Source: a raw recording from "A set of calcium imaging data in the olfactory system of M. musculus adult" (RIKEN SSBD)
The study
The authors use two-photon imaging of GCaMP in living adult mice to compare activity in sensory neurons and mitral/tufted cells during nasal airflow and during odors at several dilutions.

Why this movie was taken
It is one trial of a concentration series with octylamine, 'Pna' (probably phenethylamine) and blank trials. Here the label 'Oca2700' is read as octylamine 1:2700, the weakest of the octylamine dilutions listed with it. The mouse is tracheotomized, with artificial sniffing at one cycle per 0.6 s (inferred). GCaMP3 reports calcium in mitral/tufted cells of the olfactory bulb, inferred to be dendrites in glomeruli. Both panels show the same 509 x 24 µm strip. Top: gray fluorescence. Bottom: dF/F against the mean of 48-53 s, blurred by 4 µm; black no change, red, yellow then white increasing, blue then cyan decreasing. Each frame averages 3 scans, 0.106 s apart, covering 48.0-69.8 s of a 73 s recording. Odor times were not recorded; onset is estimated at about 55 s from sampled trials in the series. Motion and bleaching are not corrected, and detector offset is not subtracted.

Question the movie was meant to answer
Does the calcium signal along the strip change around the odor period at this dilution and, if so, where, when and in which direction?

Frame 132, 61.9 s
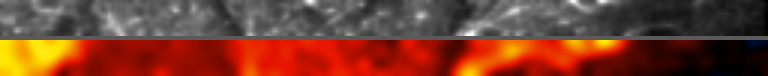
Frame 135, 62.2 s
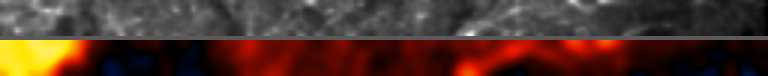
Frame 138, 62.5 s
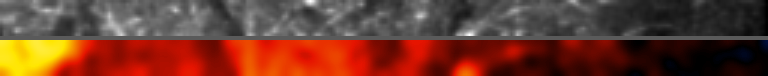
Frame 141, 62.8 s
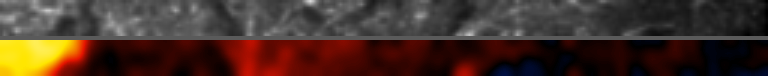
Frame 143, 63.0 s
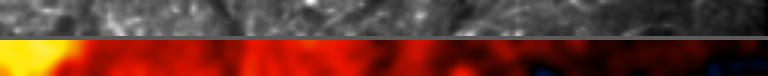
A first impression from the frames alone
Suppression turns into seconds of excitation about 6 s after the first response. Frames: both territories sit below baseline during the neighbor's response (patch from 55.3 s, middle from about 57 s). They turn positive from 61.1-61.3 s, reach their highest levels at 61.9-65.6 s and fade by about 69 s. The rise overshoots the pre-odor level instead of just returning to it, so loss of suppression alone does not explain it. Known: offset and rebound responses occur in the bulb. Inference: candidates are rebound after inhibition, an offset response of the sensory axons, or a concentration-dependent sign of response as the odor falls. The notes report that stronger octylamine excites the middle directly, so the sign may depend on concentration.

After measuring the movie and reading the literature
Glomeruli silenced by odor overshoot when odor ends
Two stretches of one mouse's olfactory bulb that went quieter during a weak smell became more active than before it for several seconds, starting at about the time the smell appears to have been switched off.

No odor or valve trace exists and odor duration was never varied, so odor offset is inferred and the mechanism untested. What is seen is solid. During the weakest octylamine, one glomerulus-sized area is strongly excited from 55.0 s while the branching patch falls about 19% and the middle stretch about 11%. Near 61 s both change sign. Averaged over whole sniffs, the patch reaches +23% at 62.9 s and the middle +35% at 62.7 s; both are near zero by 69 s. The slow recovery already under way predicts only +4% and +9%. The steps are present without sniff averaging and absent in the blank, so averaging did not make them. One correction: the middle rises slightly at 56 s before it is suppressed.

Across this trial and phenethylamine 1:300, two territories give four suppressed cases. All four step up at 61.0-62.1 s and three overshoot; the phenethylamine middle does so only weakly (+5%). All come from one mouse and one strip. At octylamine 1:300 the patch turns to excitation while odor is still on.

The timing fits an odor-off response. In all four odor trials a transient at the right of the strip comes 5.7-5.9 s after odor onset and shifts when onset is late. Yet offset-timed rises are not special to suppressed areas: the right-hand area rises, and after stronger octylamine the excited neighbor itself rises by about 40%. Prior inhibition is therefore not required. I also narrow a timing claim: the patch leads the visible neighbor's decline by averaged traces in both trials, but without averaging the neighbor already dips at 61.02 s here, so the lead holds in one of two.

Mechanism stays open. The patch keeps its sniff phase with slightly larger swings, as if airflow-driven activity rebounds. The middle shifts by 32 degrees toward the phase seen after strong octylamine, but phenethylamine shifts phases by 15-22 degrees during suppression alone, so this is weak. Lingering direct excitation, unmasked when inhibition ends, is a serious rival. Falling concentration alone predicts the wrong sign for these areas.

The phenomenon is in print: PMC13066794 images mouse mitral/tufted glomeruli, finds OFF responses inverse to ON responses and names rebound excitation after suppression. PMC11908152 describes glomeruli that go from suppressed to excited as dose rises. The source paper was not found and may plot these traces. What remains new is a low-dose, sniff-resolved example in one mouse: a sound, mostly ordinary case.

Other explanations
1) Unmasking of slow direct octylamine excitation when lateral inhibition ends (35% as main cause). For: climb of about 5%/s before 61 s; stronger octylamine excites both territories; at 1:300 the patch goes from -22% to +63% by 60 s, during the odor; middle phase shift. Against: the abrupt step; unchanged patch phase; same form in Pna300 (stronger Pna not tested).

2) Concentration-dependent sign as odor falls (15%). Across dose, weak suppresses and strong excites these two areas, so falling odor alone predicts suppression. Against it here, unless odor at the epithelium is still rising (the left territory rises to 63 s). It could explain the offset rise of the neighbor after strong octylamine.

3) Simple release from the bright neighbor's inhibition (20%). The patch's steepest rise precedes the neighbor's steepest fall by 0.74 s (column-bootstrap 0.74-0.85) here and 0.63 s (0.32-0.63) in Pna300. Against that lead, without cycle averaging the neighbor already shows a >3 SD drop at 61.02 s here, as the patch rises (61.12 s); the lead survives only in Pna300 (61.55 against 62.07 s), so 1 of 2 trials. Release alone also does not give overshoot.

4) Valve or airflow change at offset (15%). Could cause the right-hand transient and trigger the rise. Against: blank shows no multi-second rise and the two territories differ across odors. The blank may not switch flow identically.

5) OFF response already in sensory axons (25%, overlaps with 1). Not testable here.

6) Light spread from the left territory: left is +96% at 59-60.5 s while the patch is -10%, and its sniff phase differs (-108 against 127 deg), so unlikely (<5%).

7) Motion, focus, bleaching or baseline choice (<3%).

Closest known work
Nearest: PMC13066794 (passages opened), Conserved post-odor dynamics in mice and locusts, 2026. Same: two-photon calcium imaging of mitral/tufted dendrites in mouse glomeruli, 5 s odors, OFF responses anticorrelated with ON responses, and 'rebound excitation of glomeruli after suppression during odor presentations' named explicitly; says sensory neuron inhibition is unlikely to be the sole cause. Differs: GCaMP6f, other odors in mouse at a fixed concentration; it lists concentration scaling as untested. No controlled artificial sniffing appeared in the passages read. Left as new here: only the amine odors, low dose and sniff-resolved view in one mouse.

PMC11908152 (passages opened). Same: mitral/tufted glomeruli can go from suppressed to excited with concentration (DI type). Differs: no post-odor overshoot in passages read.

PMC8059884 (passages opened). Mitral/tufted suppression nearly always accompanied by suppressed glutamate input, favoring an input origin. No matching post-odor rebound in passages read.

PMC6397952 (passages opened). Mitral/tufted responses to concentration decrements, spikes, single-sniff scale; not seconds of overshoot.

PMC4219419 (passage opened). Mitral cells 'occasionally showed off-responses'.

PMC8275716 (passages opened). Suppressed mitral/tufted calcium signals; no rebound passage found.

PMC3578271 (abstract only). Juxtaglomerular neurons coding odor offset.

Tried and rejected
Averaging or excerpting as the cause: the steps exceed 3 SD in frames without sniff averaging (patch 61.12 s, middle 61.86 s), no such step in the blank. The 3-scan averaging limits timing to about 0.1 s and the sniff cycle to about 0.6 s; the excerpt (48-69.8 s) includes the return to baseline. The strip is 24 um wide and one plane, so activity outside it is unseen.

Drift, duplicates, saturation: none that explains it. Continuation of slow recovery: too small. Blank rise: absent. Light spread from the left: phase and time course differ.

My first claim that the patch clearly precedes the neighbor's decline in both trials: narrowed to 1 of 2. Generic overshoot of every suppressed area: not supported (3 of 4). OFF rises only in suppressed areas: rejected. F0 differences between trials were not interpreted because gray scaling may differ per movie.

